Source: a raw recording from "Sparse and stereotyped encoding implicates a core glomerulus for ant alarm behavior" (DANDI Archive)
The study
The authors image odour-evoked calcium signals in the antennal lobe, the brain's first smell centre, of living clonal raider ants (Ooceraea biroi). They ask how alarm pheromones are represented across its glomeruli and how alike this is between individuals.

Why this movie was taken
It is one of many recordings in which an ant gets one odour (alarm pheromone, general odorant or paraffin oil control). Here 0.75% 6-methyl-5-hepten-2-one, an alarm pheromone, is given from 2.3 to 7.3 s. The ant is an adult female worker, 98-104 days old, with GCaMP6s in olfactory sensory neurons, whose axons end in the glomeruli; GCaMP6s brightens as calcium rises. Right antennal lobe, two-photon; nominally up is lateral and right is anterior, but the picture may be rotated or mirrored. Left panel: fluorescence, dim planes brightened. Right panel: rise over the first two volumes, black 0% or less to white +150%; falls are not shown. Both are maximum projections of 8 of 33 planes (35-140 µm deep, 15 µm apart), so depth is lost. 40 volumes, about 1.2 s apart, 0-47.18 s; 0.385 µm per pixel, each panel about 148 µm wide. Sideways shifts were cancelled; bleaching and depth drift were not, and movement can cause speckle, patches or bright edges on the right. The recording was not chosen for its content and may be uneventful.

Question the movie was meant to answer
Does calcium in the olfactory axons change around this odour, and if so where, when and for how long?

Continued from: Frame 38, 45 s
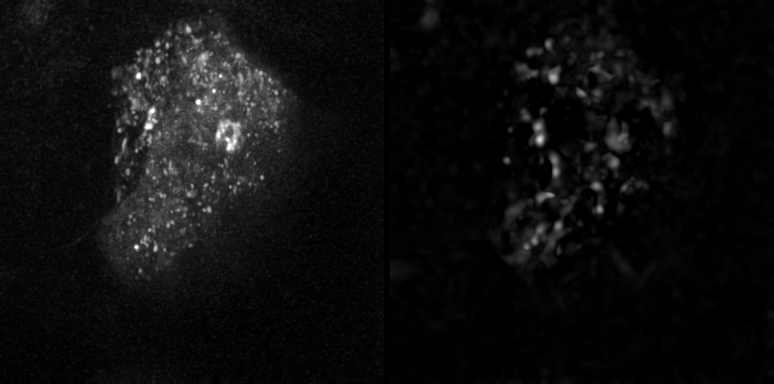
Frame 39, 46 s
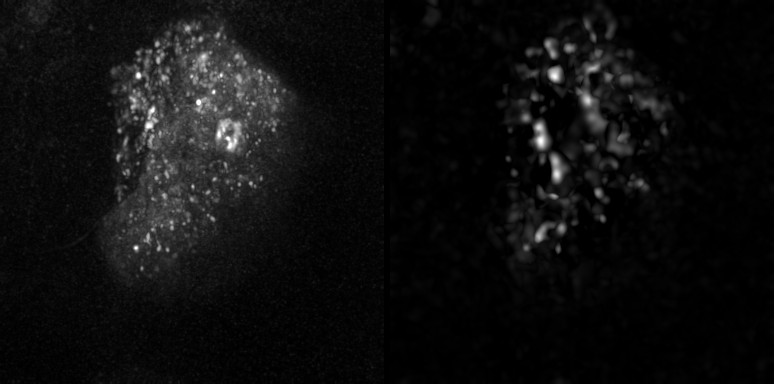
The olfactory axons brighten further along the flank, about 39 s after the odour ended, but the rise is not shared evenly across the lobe. The mid-flank cluster, the elongated site next to it and the compact flank patch all gain strength in place, and the streak beside the ring-like profile joins them one volume later, the order seen at 21 s. Calcium building in repeatedly active terminals could do this, and two successive steps up suit GCaMP6s better than a single flash.

Other sites change differently. A small spot at the flank's outer edge fades by more than half, and the narrower half loses its outer patches while a curved one forms. The isolated spot beside the lobe that rose so strongly at 2-10 s, with the outer part of the mid-flank cluster, barely rises now. A continuing shift in depth or tilt, on top of a slow drift, probably explains this mixture better than one wave of activity.

The ring-like glomerulus hardly changes: its rim stays soft, its cup-shaped rise weakens slightly, and it remains slightly brighter than at rest. It does not follow the climbing flank, and nothing links this late flank rise to the pheromone.

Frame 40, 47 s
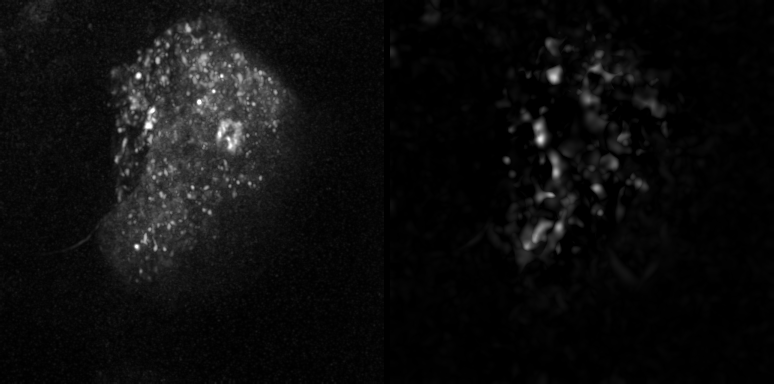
The olfactory axons lose part of the late flank rise, about 40 s after the odour ended, and the recording stops before it settles. The compact flank patch dims only modestly, and the mid-flank cluster and the elongated site next to it lose about a third, a pace that calcium clearing from GCaMP6s-labelled terminals could give. But the streak beside the ring-like profile halves, while a rounded patch near that profile brightens and the curved patch in the narrower half broadens. The fibre outside the lobe reappears, slightly raised, and a faint curved edge forms beyond the lobe. Tissue returning towards its starting depth with an offset probably explains this mixture better than a shared decay.

Over the whole recording, no site gave a convincing rise during the pulse itself, and the flank patterns recurred long afterwards. The ring-like glomerulus is the exception: it brightened from about 11-12 s, reached about a third above its neighbours by 23-24 s, and ends still above them. That is probably a delayed, lasting response in one glomerulus, though movement blurs its size. Weak responses elsewhere could be hidden, and only 8 of 33 planes are shown.

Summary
In the clonal raider ant, as in other insects, olfactory sensory neurons carry odour signals from the antenna to terminals in antennal-lobe glomeruli. GCaMP6s in these axons should report calcium entry there. During the pheromone pulse (2.3-7.3 s), flank sites rose at 2 s, faded, returned by 5 s and collapsed near 7 s. Similar sites rose again around 10, 13-16, 21-23 and 28 s, in two flashes by 36 s, in another before 44 s, and at 45-47 s. The broader end often rose with them, while patches in the narrower half rearranged. Many losses took only one or two volumes, and the more the change map lit up, the less the lobe's speckles resembled the first volumes. Repeated movement in depth is therefore the likeliest cause, with the quiet phases close to the starting position.

One glomerulus behaves differently. The ring-like profile, about 11 by 14 µm, was no brighter than at rest during the pulse. It began to outshine its surroundings at about 11-12 s, was about a quarter to a third brighter than them through most of 18-36 s, and was still about a quarter brighter at 41-44 s, when its section again matched the first volumes.

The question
This movie answers part of the question. Calcium probably rises in one glomerulus, starting about 4 s after the pheromone ended and lasting at least 30 s, with its interior weakening by 40 s. The evidence is the ring-like glomerulus at 12, 18 and 41-44 s, compared with 4 and 7 s in similar sections. In two other ants of the set given the same dose, a similarly placed glomerulus also rose late and stayed raised; in a second trial of this ant the rise was weaker, and 4-methyl-3-heptanol at the same dose gave none there. Related work in this species finds that alarm pheromones activate only a few of about 500 glomeruli (PMC11265976). The late start could reflect slow or lingering odour at this low dose, but a paraffin oil trial was not compared.

The flank and broader-end rises are not convincingly timed to the odour: the compact patch and inner mid-flank cluster raised at 12 s are raised again at 23, 36 and 47 s. A strong, lobe-wide response is not supported. Weak or brief responses could be hidden by movement, the two-volume baseline or the 25 planes not shown.

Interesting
1. The ring-like glomerulus seems to respond late and for long. Lasting odour at the antenna, or slow firing in one receptor type, could prolong it. I am moderately confident of the calcium rise, less so that the pheromone caused it. Repeated pheromone and paraffin oil trials, with an odour sensor at the antenna, would test this.

2. The lobe seems to move in irregular swings, about two to seven seconds apart. Haemolymph pumping or muscle contraction could drive them. I am fairly confident of movement, but not of its source. Imaging a calcium-insensitive marker with GCaMP6s, while filming the body, would test this.

3. The compact flank patch and inner mid-flank cluster recur in the same places throughout, while the isolated spot and the cluster's outer part rise strongly only up to about 16 s. Repeatedly active terminals could do the first, but axons displaced by swings, on top of a slow drift, explain both. Depth-corrected recordings with a longer baseline would separate these explanations.

